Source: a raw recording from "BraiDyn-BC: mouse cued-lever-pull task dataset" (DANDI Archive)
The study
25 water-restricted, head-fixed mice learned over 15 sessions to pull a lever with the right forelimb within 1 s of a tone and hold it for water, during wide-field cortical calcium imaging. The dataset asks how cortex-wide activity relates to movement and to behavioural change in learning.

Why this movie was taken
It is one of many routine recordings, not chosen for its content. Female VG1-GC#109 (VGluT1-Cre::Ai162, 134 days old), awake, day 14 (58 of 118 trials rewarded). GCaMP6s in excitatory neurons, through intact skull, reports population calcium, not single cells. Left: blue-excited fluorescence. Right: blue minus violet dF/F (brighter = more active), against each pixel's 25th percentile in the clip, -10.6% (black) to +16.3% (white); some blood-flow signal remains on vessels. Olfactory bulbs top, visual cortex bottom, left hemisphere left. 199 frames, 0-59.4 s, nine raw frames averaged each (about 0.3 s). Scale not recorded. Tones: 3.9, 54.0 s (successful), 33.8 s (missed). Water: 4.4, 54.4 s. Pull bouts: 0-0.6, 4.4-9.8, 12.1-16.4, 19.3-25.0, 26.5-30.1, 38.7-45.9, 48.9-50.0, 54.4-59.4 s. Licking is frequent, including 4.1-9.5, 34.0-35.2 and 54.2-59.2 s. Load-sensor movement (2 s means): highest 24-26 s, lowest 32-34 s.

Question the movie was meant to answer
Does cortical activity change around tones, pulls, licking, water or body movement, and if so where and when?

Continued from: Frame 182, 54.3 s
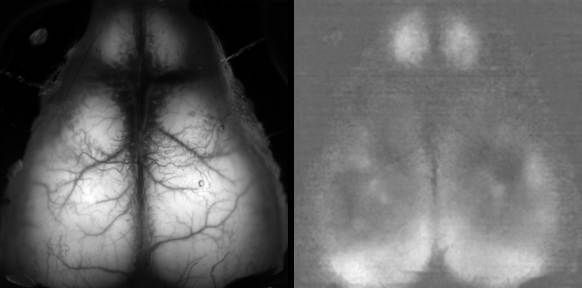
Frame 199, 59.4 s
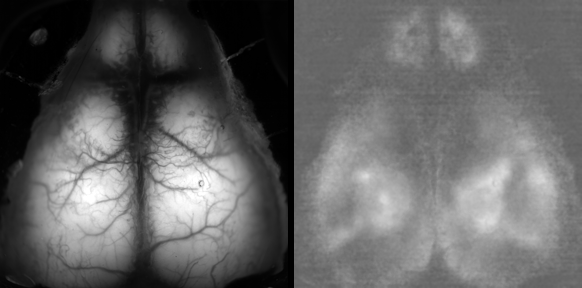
The second rewarded pull recruits sensorimotor cortex again, but with the opposite hemispheric bias and a longer-lasting limb response. By 54.9-55.2 s, after pull and water at 54.4 s, anterolateral frontal and lateral bands are active on both sides, probably with licking. Visual activity is at its highest, while medial frontal cortex stays near baseline without a surge. The limb areas are about equal on the two sides until 54.9 s; from 55.2 s the strongest focus is on the right, opposite the non-pulling limb. It lies at the anterolateral border of the limb field, where forelimb input is likely, so left-paw bracing or posture is plausible. The left focus of the first trial lay farther back in the limb field, so the two rewarded trials differ in body part as well as side.

Frontal and visual activity fade by 57.0 s although licking continues, so they mainly follow onset. The right focus persists through 57.6 s as medial frontal cortex sinks slightly below baseline. Left limb cortex catches up by 58.2-58.5 s, and both patches stay broadly active at 59.4 s, with lateral bands returning. Changing body movement probably explains this better than a steady hold. The bulbs, raised at the start, drop to about baseline by 55.2 s, rise again by 57.0 s and fall by 58.5 s, perhaps with sniffing.

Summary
Excitatory neurons across the dorsal cortex switch between a movement-related state and a waiting state, and GCaMP6s reports this as smoothed population calcium. During movement, presumed limb-trunk somatosensory cortex is active in both hemispheres, probably through limb and postural feedback (0.0, 13.2-15.0, 25.5, 45.6, 57.6-59.4 s). Presumed mouth, far-lateral and anterolateral frontal areas join variably, often as a lick bout starts (4.2, 11.7, 30.6, 34.2, 48.9 s). Between movements the limb areas sink while medial frontal cortex, often with presumed retrosplenial cortex, stays at or above baseline or rises (3.0, 11.4, 18.0, 32.1-33.6, 36.6, 47.1-48.0 s). Two frontal signals differ: brief anterolateral surges, mostly lick-linked (18.3 s is an exception without lick contact), and more sustained medial activity with little movement, after release (3.0, 46.8 s) and again close to some pulls (19.2, 48.9 s). Neither is a specific command to pull. Frontal-to-limb handovers are common, but some pulls begin with lateral areas prominent and limb cortex only weakly active (26.7-27.9, 49.2 s). Both rewarded pulls recruited sensorimotor cortex, with a left posterior limb-field bias at 4.8 s and a right, probably forelimb, bias at 55.2 s.

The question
Partly. The clearest relation is with body movement: averaged over 2 s, limb-trunk activity follows the load sensor closely (correlation about 0.9), as it does in two other sessions of this mouse, and more closely than it follows the lever (about 0.6). Limb-trunk cortex usually rises around pull onset (12.3, 19.8, 39.3 s), sometimes before it (4.2, 38.1 s) or late (28.5, 50.1 s), and falls around or after release. Lick-bout onsets are accompanied, within about half a second, by rises of roughly 5% in mouth, far-lateral, anterolateral frontal and also limb areas, and a smaller rise in medial frontal cortex; mouth areas can peak after contacts end (28.5, 50.4 s). The missed tone was followed by licking, frontal, then limb activity without a pull (34.2-35.7 s). Tone, licking and movement overlap; only two water deliveries and 0.3 s averaging prevent isolating sound, reward or command signals.

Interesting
First, the olfactory bulbs swing strongly. They tend to be low when medial frontal cortex is high and to follow limb activity by about 0.6 s, so they can rise while cortex is already falling (17.1, 50.7 s). Sniffing could drive this. I am confident of the partial independence, but unsure of the cause; record nasal airflow, and block the nostrils or control odour.

Second, medial frontal and retrosplenial areas stay active while limb-trunk and mouth areas are deeply low (33.9, 37.5 s). This could be a waiting or withholding network, a state that follows stopping, or simply lost sensory drive. Suppression of tongue-jaw cortex helps mice withhold licks in another task (PMC8285666), but this reporter cannot show inhibition. The pattern is clear, its meaning uncertain; compare quiet periods inside and outside the task, image inhibitory neurons, and silence medial frontal cortex.

Third, limb activity can favour the right hemisphere, opposite the non-pulling limb (15.0, 55.2-57.6 s), and can occur without a pull (34.8-35.7 s). Left-paw bracing or posture may contribute. I am confident that pulling alone is insufficient; track both forepaws, measure forces and map limb areas by touch.

